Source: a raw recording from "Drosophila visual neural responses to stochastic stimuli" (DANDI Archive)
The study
The authors image neurons of the motion-detection circuit in the optic lobe of living fruit flies during visual stimulation. They alter ion channel expression in single cell types to ask how the timing of excitatory and inhibitory inputs relates to the speed tuning of the direction-selective T4 and T5 cells.

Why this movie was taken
It is one of many recordings collected to measure the response dynamics of individual cell types in control and manipulated flies. This is a female control fly with no manipulation listed. Mi1 neurons, excitatory inputs to T4, express GCaMP6f, which brightens as calcium rises (two-photon, 930 nm excitation). There is one fluorescence panel. The clip covers 0 to 59.69 s in 195 frames, each averaging 4 raw frames at a stated 13 Hz (about 0.31 s per frame; the series header says 3 Hz, taken to be an error), so fast changes are blurred. The stimulus during the clip is not stored and the scale is not recorded. Frames appear already motion-corrected; jumps or black margins may remain, and 9 strongly shifted raw frames were moved back. Light smoothing, fixed contrast, 2x enlargement. Stripes or uniform flicker are probably stray stimulus light. The clip was not chosen for its content and may be uneventful.

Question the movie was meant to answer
Does Mi1 fluorescence change over the minute, and if so where, when and how uniformly across the field?

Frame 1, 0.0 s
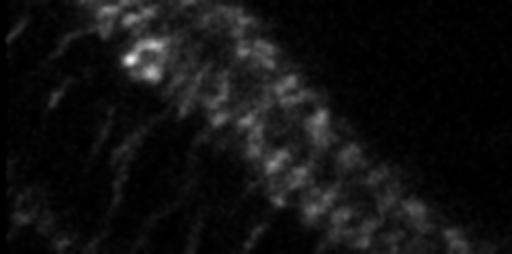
Mi1 is a columnar neuron of the fly medulla, repeated about once per point in visual space. From other work, each cell receives lamina input, mainly from L1, depolarises to local brightening, and sends its axon through the medulla with arbors near layers M1, M5 and M9-M10. In M10 it excites T4 dendrites, which combine this input with differently timed excitation and inhibition to become direction selective. Mi1 kinetics therefore help set T4 speed tuning, and this control recording samples those kinetics through GCaMP6f, which reports the calcium that follows depolarisation.

Here the Mi1 arbors form a diagonal band of varicose clusters, in places as two rows, as expected of repeated columns within a layer. Thin neurites run across the dim neuropil on one side and probably link this layer to other Mi1 arbors, including the faint patch at the far corner. The dark opposite side lacks labelled processes. I would guess the band is the M9-M10 output layer, but one plane cannot settle that.

Calcium is readable throughout the band but uneven. One ring-shaped cluster at the band's edge is brightest, which could reflect higher calcium, stronger expression or better focus. A single frame cannot separate these, so this is only a starting reference.

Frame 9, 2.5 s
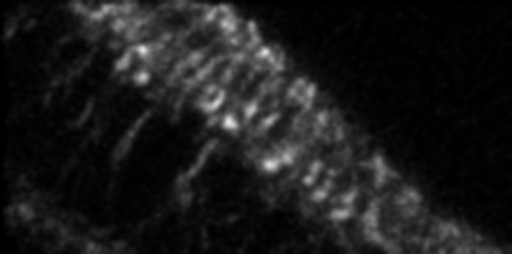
Mi1 calcium probably rises across most of the array between 0.6 and 1.2 s. From 0.9 to 1.2 s the arbors keep nearly the same layout, yet about nine tenths of the band brightens, typically by a quarter, and so do the ring-shaped cluster, the neighbouring boutons and several neurites. A shared depolarisation, perhaps visually driven, fits a gain so widespread and so well matched in shape. A small focus shift contributes earlier, because some arbors change shape between 0 and 0.9 s. The ring and much of the band then partly fade by 1.8 to 2.2 s.

Between 2.2 and 2.5 s the imaged slice moves in depth, so the final pattern shows different arbors and is not in itself a calcium response. The varicosities rearrange along the whole band: the ring shrinks and dims, a small ring and new bright boutons appear farther along the same edge, and a different neurite joins the band. Neurons cannot remodel in 0.3 s, so movement of the living fly's brain is the likely cause. The band as a whole is brighter at this new depth, which leaves open whether calcium is still rising.

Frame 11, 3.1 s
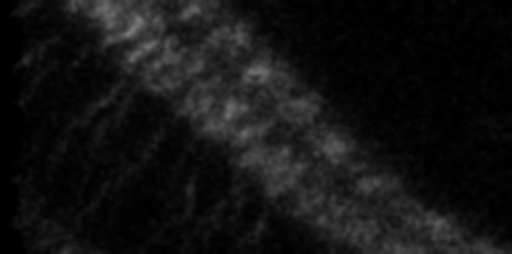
The fly's brain is still moving, and the Mi1 array passes through the imaged slice so quickly that this interval says little about calcium. At 2.8 s the arbors are still crisp, but many boutons and neurites have already been exchanged for others. By 3.1 s the whole band has dimmed and its varicosities have smeared into a diffuse texture, while a dark margin on one side marks a large sideways correction.

A shared fall in calcium should dim the same boutons in place, because GCaMP6f can lose much of its signal within a few hundred milliseconds without altering arbor shape. Here the pattern itself is replaced, so motion within the averaged frame, a new depth, or both explain the loss better. A calcium drop beneath it cannot be excluded.

The new slice catches several thin, roughly parallel neurites leaving the band, which fits axons of neighbouring columns linking Mi1 arbors in different layers.

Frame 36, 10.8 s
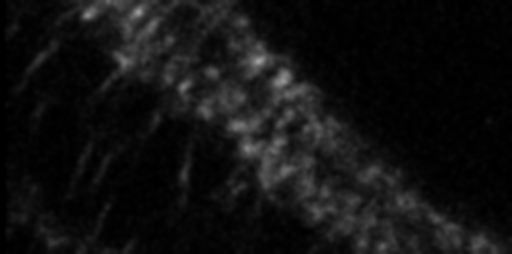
Mi1 calcium probably falls across much of the array after about 4.4 s and stays low until about 9.2 s. At 8.3 to 9.2 s the slice returns to the ring layout of 1.2 s with closely similar arbors, yet the band is about a third dimmer. At a second depth, the layout of 4.3 s recurs at 7.4 and again by 10.8 to 11 s, dimmer by a quarter or more, with the neurite-side boutons losing most and some outer-edge ones least. A focus error would have to recur at both depths, so weaker excitation of Mi1 is likelier. The ring falls less than its neighbours.

The low phase is not flat. Between 9.2 and 9.5 s the array brightens by about a fifth with similar shapes, and by 10.5 s it is dim again, although the arbors have changed by then.

The same arbors leave and return, so the fly's brain is probably moving back and forth through a few depths rather than drifting steadily. The diffuse layout of 3.1 s largely recurs at 6.8 s, which makes a different depth a better explanation for that dimming than motion blur alone.

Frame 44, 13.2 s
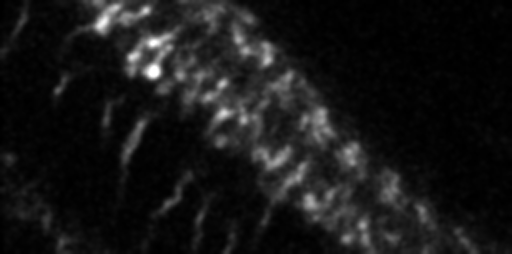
Mi1 calcium probably rises across the array at about 12.6 to 13.2 s, after a long low phase. Between 12.9 and 13.2 s the arbors keep nearly the same shapes, yet over nine tenths of the band brightens, typically by a fifth, along both edges and in the ring. The gain since 12.6 s is nearly a third, again with a similar layout, and at 13.2 s the array is far brighter than at 8.9 s, when the ring layout was much the same. A shared depolarisation of Mi1 explains this better than focus alone, although the processes also sharpen slightly: a thin branch joins the ring's round bouton by 12.9 s, and one neighbouring bouton dims.

The earlier changes are mostly movement. From 10.8 to 11.7 s the dim, diffuse layout drifts. By 12.0 s a ring of three bright boutons has appeared on the neurite side, probably the cluster seen earlier, and the neurites leaving the band have also changed, so the brain has shifted depth again.

The clusters along the outer edge now look regularly spaced, as expected if each belongs to a neighbouring column.

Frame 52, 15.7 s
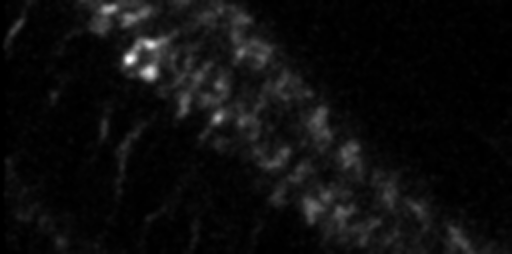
Mi1 calcium probably falls across much of the array between 14.8 and 15.4 s, ending the bright phase that began near 13 s. From 13.2 to 14.8 s the arbors stay bright in a fairly stable layout, although some boutons sharpen while the ring's round bouton weakens, as small depth shifts would cause. At 15.4 s the ring, the paired boutons beside it and the neurites largely regain their 13.2 s shapes, yet nearly the whole band is dimmer, typically by a third. Matching shape with less signal favours falling calcium over lost focus, and GCaMP6f can decay this fast. The ring falls with the rest, so it is not insulated from the change. Because Mi1 responds to brightening in other work, a darkening stimulus could be responsible, but no stimulus record confirms this.

By 15.7 s the ring has become three compact boutons, as around 12.0 s, and the neurites have changed, so depth shifts again and the ring's renewed brightness is hard to interpret.

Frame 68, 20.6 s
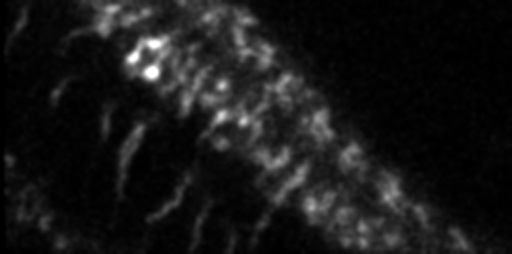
Mi1 calcium probably stays low until about 19.4 s and then more than doubles across the array by 20.6 s. The ring, the boutons farther along the same edge and the outer-edge clusters largely match their 15.7 s layout at 20.6 s, yet every part of the band is brighter, typically twofold. The 19.4 s arbors also match those at 20.6 s fairly well while being less than half as bright, so the rise takes roughly a second, with its midpoint near 20 s even though the brain is moving at that moment.

The low phase before it is real and deep. The brain shifts through other depths between 16.6 and 18.2 s, but at 19.1 s the slice regains the 12.0 s layout and is more than a third dimmer, so lost focus does not explain the dimming.

Neurites leaving the band brighten with the boutons, as expected if depolarisation spreads along Mi1 axons and opens calcium channels beyond the terminals. Some look longer or newly visible, however, so a small depth difference probably adds to the gain. A shared brightening stimulus is a plausible but unrecorded cause.

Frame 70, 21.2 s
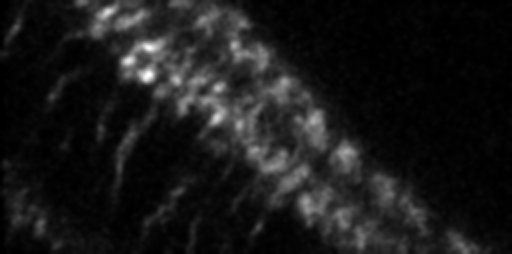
Mi1 calcium probably stays raised across much of the array, with no sign yet of the shared fall suspected around 15 s. At 20.9 s the ring and most boutons on both edges hold close to their 20.6 s brightness, so the rise lasts at least two frames rather than being a single-frame flicker.

By 21.2 s the ring dims moderately, but a small bouton beside it brightens and the outer-edge clusters stay bright though less sharp. A faint round bouton farther along the neurite side is nearly lost, and several neurites dim or break up. This mixture fits another small change in depth better than a common calcium drop, although local decay in the ring's cells remains possible.

The same shift reveals anatomy: the thickest neurite, which ended short of the band at 20.6 s, now reaches toward it near the ring. It is probably an Mi1 axon crossing the slice obliquely, not growing.

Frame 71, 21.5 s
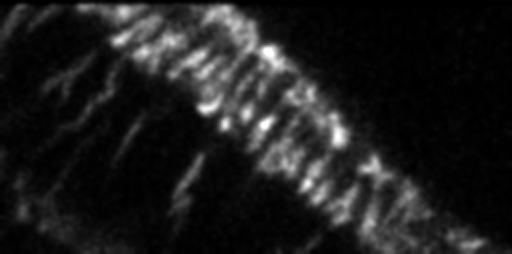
The fly's brain has probably moved abruptly to another depth and sideways, returning to the slice seen briefly at 2.8 s. Between 21.2 and 21.5 s the ring and rounded clusters give way to slender, roughly parallel processes spanning the band, and the neurites outside it are replaced by others. Neither remodelling nor calcium entry could rearrange arbors this way in 0.3 s. The crescent on the neurite side, the boutons beside it and the thick forked neurite outside the band all recur from 2.8 s, once the sideways displacement is allowed for.

This depth shows the columnar organisation most clearly so far: processes run from one edge of the band to the other at fairly regular spacing, with swellings near both edges. They are probably Mi1 axon segments linking two tiers of arbor. That fits the guess of M9-M10, though other layers remain possible.

The brightest boutons have no secure match at 21.2 s. Against the 2.8 s layout, however, the band is at least as bright, by roughly a sixth, so Mi1 calcium is probably still high here, as it seemed to be at 20.6 to 21.2 s.

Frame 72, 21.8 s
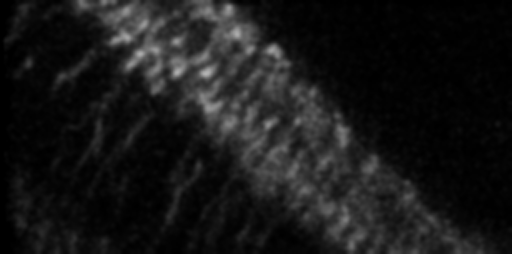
The fly's brain is probably still moving, carrying the Mi1 array out of the plane that showed its columns so clearly, so this dimming is weak evidence for falling calcium. A calcium fall should fade the boutons in place and leave the gaps between columns dark. Instead, those gaps fill with faint, fine-grained signal as the bright boutons dim, most completely in the half of the band farther from the ring. The neurites change too: the thick segment outside the band gives way to a slender forked one, and several new thin ones appear nearby.

Some structures survive as dimmer versions of themselves, including the crescent, an oblong bouton in mid-band and two outer-edge boutons. The averaged frame may therefore mix two depths, or the shift may be small enough for large boutons to remain partly in focus. Some calcium decay in those boutons is possible. The fine-grained texture looks like that of 3.1 and 6.8 s, but the boutons and neurites do not line up with either, so this is not a demonstrated return to the same depth.

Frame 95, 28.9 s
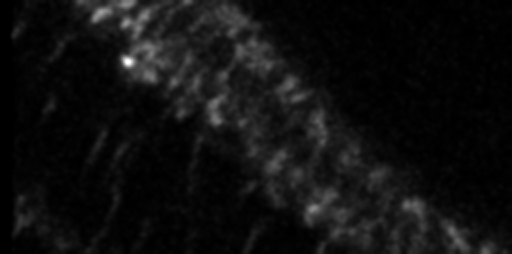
Mi1 calcium probably falls across much of the array just before 25 s and stays low, the second well-matched fall, about 10 s after the one near 15 s. From 24.3 to 25.2 s the boutons near the neurite side, a round bouton in mid-band and several neurites keep nearly the same arrangement, yet over nine tenths of the band dims, typically by a quarter. Part of the later fading, through 27.7 s, could be defocus, because the arbors also blur. By 28.3 s, however, the slice closely regains its 24.6 s layout and is more than a third dimmer, and most of the band remains dim at 28.9 s although many processes are sharp. A sustained loss of excitatory drive, perhaps from darkening, would explain this; bleaching seems too slow for the first drop.

Earlier, the whole band was brighter at 23.1 s than at 21.8 s, but its layout had changed, so a further calcium rise there is uncertain.

One bouton on the neurite side becomes the brightest by 28.9 s, against the general dimming. It may have a local calcium rise, or simply have moved into focus.

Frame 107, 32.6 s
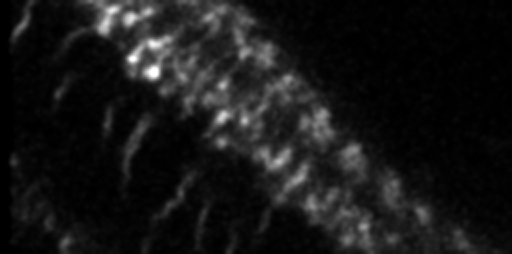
Mi1 calcium probably stays low until about 30.8 s and then rises across the array by 32.3 s, roughly 10 s after the rise near 20 s. The paired elongated boutons near the neurite side and most outer clusters keep roughly the same layout up to 30.8 s, with no lasting band-wide brightening. The single bright bouton of 28.9 s is still strong at 29.5 s but fades by 30.2 s, while some outer-edge boutons sharpen and brighten slightly, which a small depth shift could explain.

The fly's brain then moves more strongly, but two depths agree on the rise. At 31.4 s the slice resembles its 27.1 s layout and is nearly half as bright again. At 32.3 s the arbors, though less sharp, resemble those at 30.5 s and are brighter by more than a quarter. Defocus should dim boutons, not brighten them, so renewed excitation of Mi1 is likelier.

By 32.6 s the ring, probably the one seen at 20.6 s, is compact and very bright, and several neurites are crisp. Return to that depth explains the ring's own gain, but the band well away from it is also bright.

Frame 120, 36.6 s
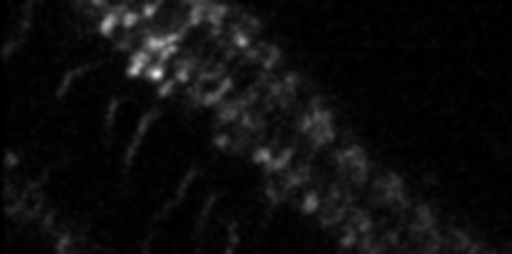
Mi1 calcium probably dips briefly at 33.8 to 34.2 s, recovers, and then falls across much of the array from about 35 s to 36.6 s. At 34.2 s the arbors closely match those at 33.2 to 33.5 s, yet the band is about a quarter dimmer; by 34.5 to 34.8 s the same layout is bright again. A short lapse in excitation within a longer active phase would do this, although some processes change shape at 33.8 s, so movement adds to the dip.

The later fall is larger and lasts longer. At 36.0 s the layout is close to that of 35.1 s and already somewhat dimmer. By 36.6 s the ring's round bouton, the small boutons beside it and the curved arbor farther along the band keep nearly the same shapes as at 36.0 s, yet nine tenths of the band dims, typically by a quarter, as do several neurites. Less excitatory drive, perhaps from darkening, could lower calcium this fast; bleaching would be slower. A small depth shift probably contributes, because by 35.4 s the ring has opened into short branches and beads, and one neurite at the margin nearly vanishes by 36.6 s while a curved one sharpens.

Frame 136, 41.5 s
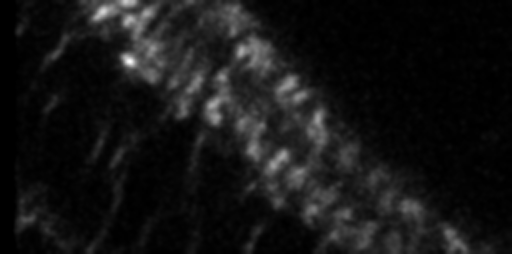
Mi1 calcium probably keeps falling until about 39.1 s and then rises across the whole array by 41.5 s. Between 37.2 and 37.5 s the arbors hold their shape fairly well while dimming by about a fifth, and at 39.1 s the array reaches one of its lowest levels. At 38.2 to 38.5 s the slice already shows much of the 41.5 s layout: the bright bouton on the neurite side, the curved arbor farther along the band and the paired short neurites outside it. By 41.5 s these arbors are more than twice as bright on both edges, so a change of depth alone explains the gain poorly.

The rise begins at about 39.4 to 39.7 s. Different neurites enter the band at 40.0 s, but by 40.3 s the slice again resembles that at 39.4 s and is two thirds brighter. The signal climbs for about two seconds, and GCaMP6f can rise faster than that, so sustained or repeated excitation, perhaps from brightening, is plausible. Better focus probably adds to the gain as the arbors sharpen.

This is the latest of several rises spaced roughly 10 s apart, which hints at a repeating drive.

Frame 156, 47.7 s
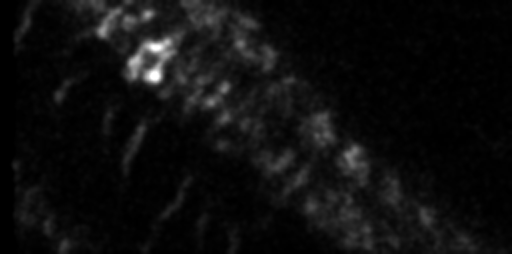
Mi1 calcium probably stays high until about 44.6 s, apart from a brief dip at 43.7 s, and then falls across much of the array by 47.7 s. From 43.4 to 43.7 s the arbors barely change shape while the band dims by about a sixth, and by 44.0 s it is bright again, so the dip is more likely a short lapse in excitation than movement.

The later fall is supported at two depths. At 46.8 s the slice regains much of its 41.5 s layout, including the bouton on the neurite side and the thin neurites outside, yet nearly everything is dimmer. At 47.7 s it returns to the ring layout of 42.2 to 42.5 s, and the rest of the band is about half as bright. A focus error would have to recur at both depths, so reduced excitation, perhaps from darkening, is likelier. The diffuse arbors at 45.5 s blur the timing, but most of the fall comes between 44.9 and 45.8 s.

The ring loses much less than the rest. Its cells may express more GCaMP6f or keep higher calcium, though display saturation hides part of any change. It did dim with the band at 15.4 s, so its persistence varies.

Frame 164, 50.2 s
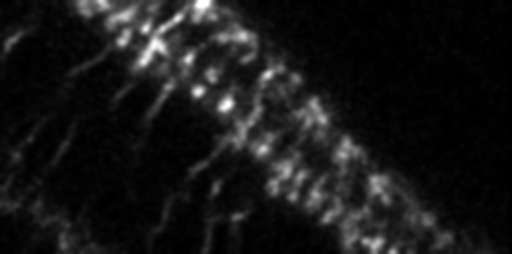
Mi1 calcium probably rises across the whole array between 49.8 and 50.2 s, the best-matched shared increase so far. The forked process, the two round boutons on the neurite side, the curved arbor and the outer-edge clusters keep nearly the same shapes, yet almost all brighten within one frame, as do several neurites. Stray stimulus light is unlikely, because the unlabelled tissue stays dark. A common depolarisation, perhaps from brightening, fits best, since GCaMP6f can rise this fast, although slight sharpening suggests focus adds something. The gain from 49.2 to 49.8 s is less secure, because several processes also change shape.

Before this, the array is still dim at 48.0 s, consistent with continued low calcium. By 48.6 s the brain has shifted depth and the ring is replaced, so its loss is not a response.

At 50.2 s one process appears to run from the outer-edge boutons through the band into a neurite, strengthening the reading of these neurites as Mi1 axons joining both arbor tiers.

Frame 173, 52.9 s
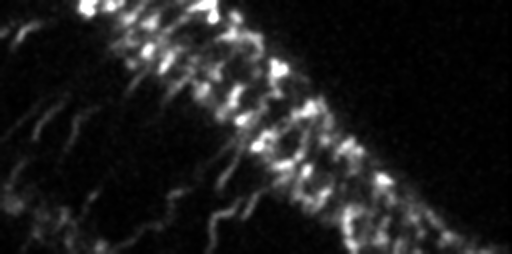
Mi1 calcium probably stays high after the rise at 50.2 s and climbs further to about 52.0 s, interrupted by two brief dips. At 50.5 s the forked process, round boutons, outer-edge clusters and neurites keep nearly the same shapes, yet most dim, by about a fifth, and by 50.8 s the array is almost back to its 50.2 s level. A second, shallower dip comes at 52.6 s, and by 52.9 s the array is more than a third brighter again with a similar layout. The dips therefore ride on a sustained active phase and do not end it. A fluctuating stimulus that excites Mi1 repeatedly could do this, although motion within one averaged frame could add to a single-frame dip.

From 51.7 s the brain drifts slowly in depth: a slender process gradually links an outer-edge cluster to the neurite-side arbors, and the forked process loses its neurite as a neighbouring one lengthens. At 52.9 s many boutons on both edges are very bright, some beyond the display range, and new focus may explain a few of them.

This slice shows Mi1 processes enclosing dark gaps between the two tiers, probably filled by unlabelled neurites of other medulla cells.

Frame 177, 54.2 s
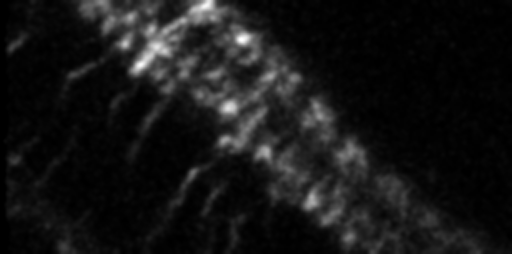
The fly's brain shifts in depth again, first gradually and then abruptly, so the dimming of the Mi1 array by 54.2 s is not good evidence for falling calcium. From 52.9 to 53.5 s most boutons on both edges keep their shapes and stay bright, apart from small flicker. Mi1 calcium therefore probably remains fairly high over that time, with no repeat of the clear shared dip at 50.5 s.

At 53.8 s a compact bouton pair on the neurite side opens into a small loop, and a neurite now runs into the band beside it, while several large boutons stay bright. A calcium fall would not redraw the arbors this way. By 54.2 s nearly all boutons and neurites are replaced. The new neurites are fairly crisp although much of the band is diffuse, so a different depth explains the texture better than motion blur alone.

One long, bright process now crosses the band from edge to edge, probably an Mi1 axon segment joining the two arbor tiers.

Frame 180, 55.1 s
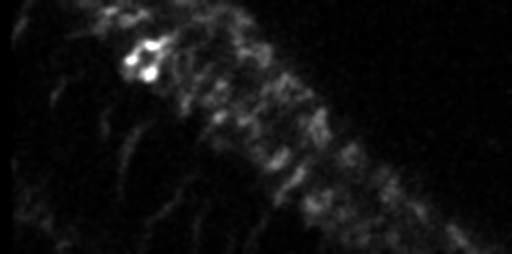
Mi1 calcium probably falls across much of the array between 54.8 and 55.1 s, after the fly's brain abruptly returns to the ring's depth. By 54.5 s the long crossing process has been replaced by the ring, and different neurites and boutons fill the slice, so its appearance is not a response.

The layout and overall brightness then hold from 54.5 to 54.8 s. By 55.1 s several paired boutons in mid-band and along the neurite side keep their positions, yet most of the band dims, typically by a fifth, and the neurites outside fade with it. Falling calcium after reduced excitation would do this, and it comes about 10 s after the fall that began near 45 s.

Focus is not constant, however: a small bouton below the mid-band pairs nearly disappears, while the ring's branches condense into three compact boutons and one brightens. Some outer-edge clusters also hold up or sharpen. The ring's persistence matches its behaviour at 47.7 s, when the array was also dim, so it does not rule out a shared fall. Slow depth drift could still explain part of the change.

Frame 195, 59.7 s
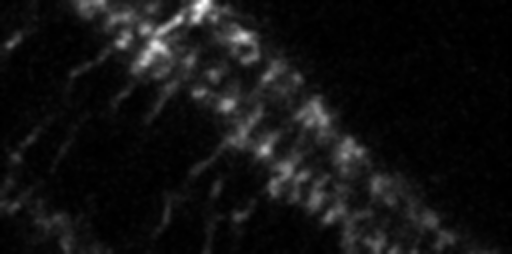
Mi1 calcium probably continues to fall after 55.1 s, stays low for several seconds and rises again between 59.1 and 59.7 s. The arbors are diffuse from 56.0 to 57.2 s, but the ring layout returns by 57.5 s, and at 57.8 s it closely matches that of 54.5 to 54.8 s with the band nearly two fifths dimmer. The ring itself loses much less. From 59.1 to 59.7 s the boutons on both edges and the neurites outside keep similar layouts, yet over nine tenths of the band brightens, typically by two thirds, while unlabelled tissue stays dark. A shared depolarisation, perhaps from brightening, fits best. The crossing process gains little and looks thicker, so a small focus change probably contributes.

Between 57.8 and 59.1 s the ring turns gradually into the crossing process as the slice drifts. Both may belong to one strongly expressing Mi1 cell, which would explain their persistent brightness.

Over the minute, Mi1 calcium rises and falls together across the array about every 10 s, with roughly half of each cycle high and half low. The brain's depth shifts do not follow this rhythm, so a repeating drive, probably visual, is the likelier cause.

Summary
Mi1 neurons repeat across the fly medulla and, from other work, carry brightening signals to T4 dendrites as a main, putatively excitatory input [PMC5435463]. Depolarisation admits calcium, which GCaMP6f reports. Here varicose Mi1 arbors form two tiers, probably within M9-M10, joined by apparent axon segments (clearest around 21.5 and 54.2 s).

Mi1 calcium probably rises and falls together across the array about every 10 s. High phases lie near 1-4, 13-15, 20-25, 31-35, 41-45 and 50-54 s, and low phases between them, until a new rise at 59.1-59.7 s. Between frames with matched arbors the falls are about a quarter to a half, and some rises are twofold or more. Shorter dips at 33.8-34.2, 43.7, 50.5 and 52.6 s interrupt the high phases. Meanwhile brain movement repeatedly brings different arbors into the slice, without neuronal remodelling, but it does not follow the 10 s rhythm.

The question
Yes, Mi1 fluorescence changes over the minute, and most of the slow change is a shared cycle of 10 s, roughly five high and five low. It remains when only frames with similar arbor layouts are compared. Both edges and all stretches of the band peak within about 0.4 s of one another, and the neurites join in, so the timing is nearly uniform. The size is less so: the swing is largest in mid-band and smaller at the ends and in the ring. The best single steps are the rise at 49.8-50.2 s and the falls at 13.2-15.4 and 42.2-47.7 s.

A repeating visual stimulus is the likely cause. Another control fly and two manipulated flies of the dataset show a rhythm of 9.9-10.0 s (weak in one), though a second control does not. The stimulus is unrecorded, so brightening cannot be told from flicker. Depth shifts, saturation and unequal expression still prevent a secure map of single cells.

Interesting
The low phases are not equally deep. At matched layouts, those near 16-19 and 37-39 s are about a fifth to a third dimmer than those near 5-9 and 25-30 s. The stimulus may alternate between two backgrounds, or Mi1's resting excitation may drift. The difference is fairly secure, the cause is a guess. Aligning the fluorescence with the stimulus record, trial by trial, would decide.

The ring cluster, probably one or a few Mi1 cells, loses only about a seventh of its signal by 47.7 s while the rest of the band halves, yet it dims with the band at 15.4 s. It could have higher resting calcium, a different receptive field or simply more GCaMP6f, and saturation hides part of its change. A co-expressed calcium-insensitive red protein, imaged in volume without saturation, would separate these.

Neurites dim and brighten with the boutons. Depolarisation may open calcium channels along the axon, or calcium may spread from the terminals. My confidence in the shared change is good, in either mechanism low. Fast calcium and voltage imaging, with calcium channel knockdown in Mi1, could test this.

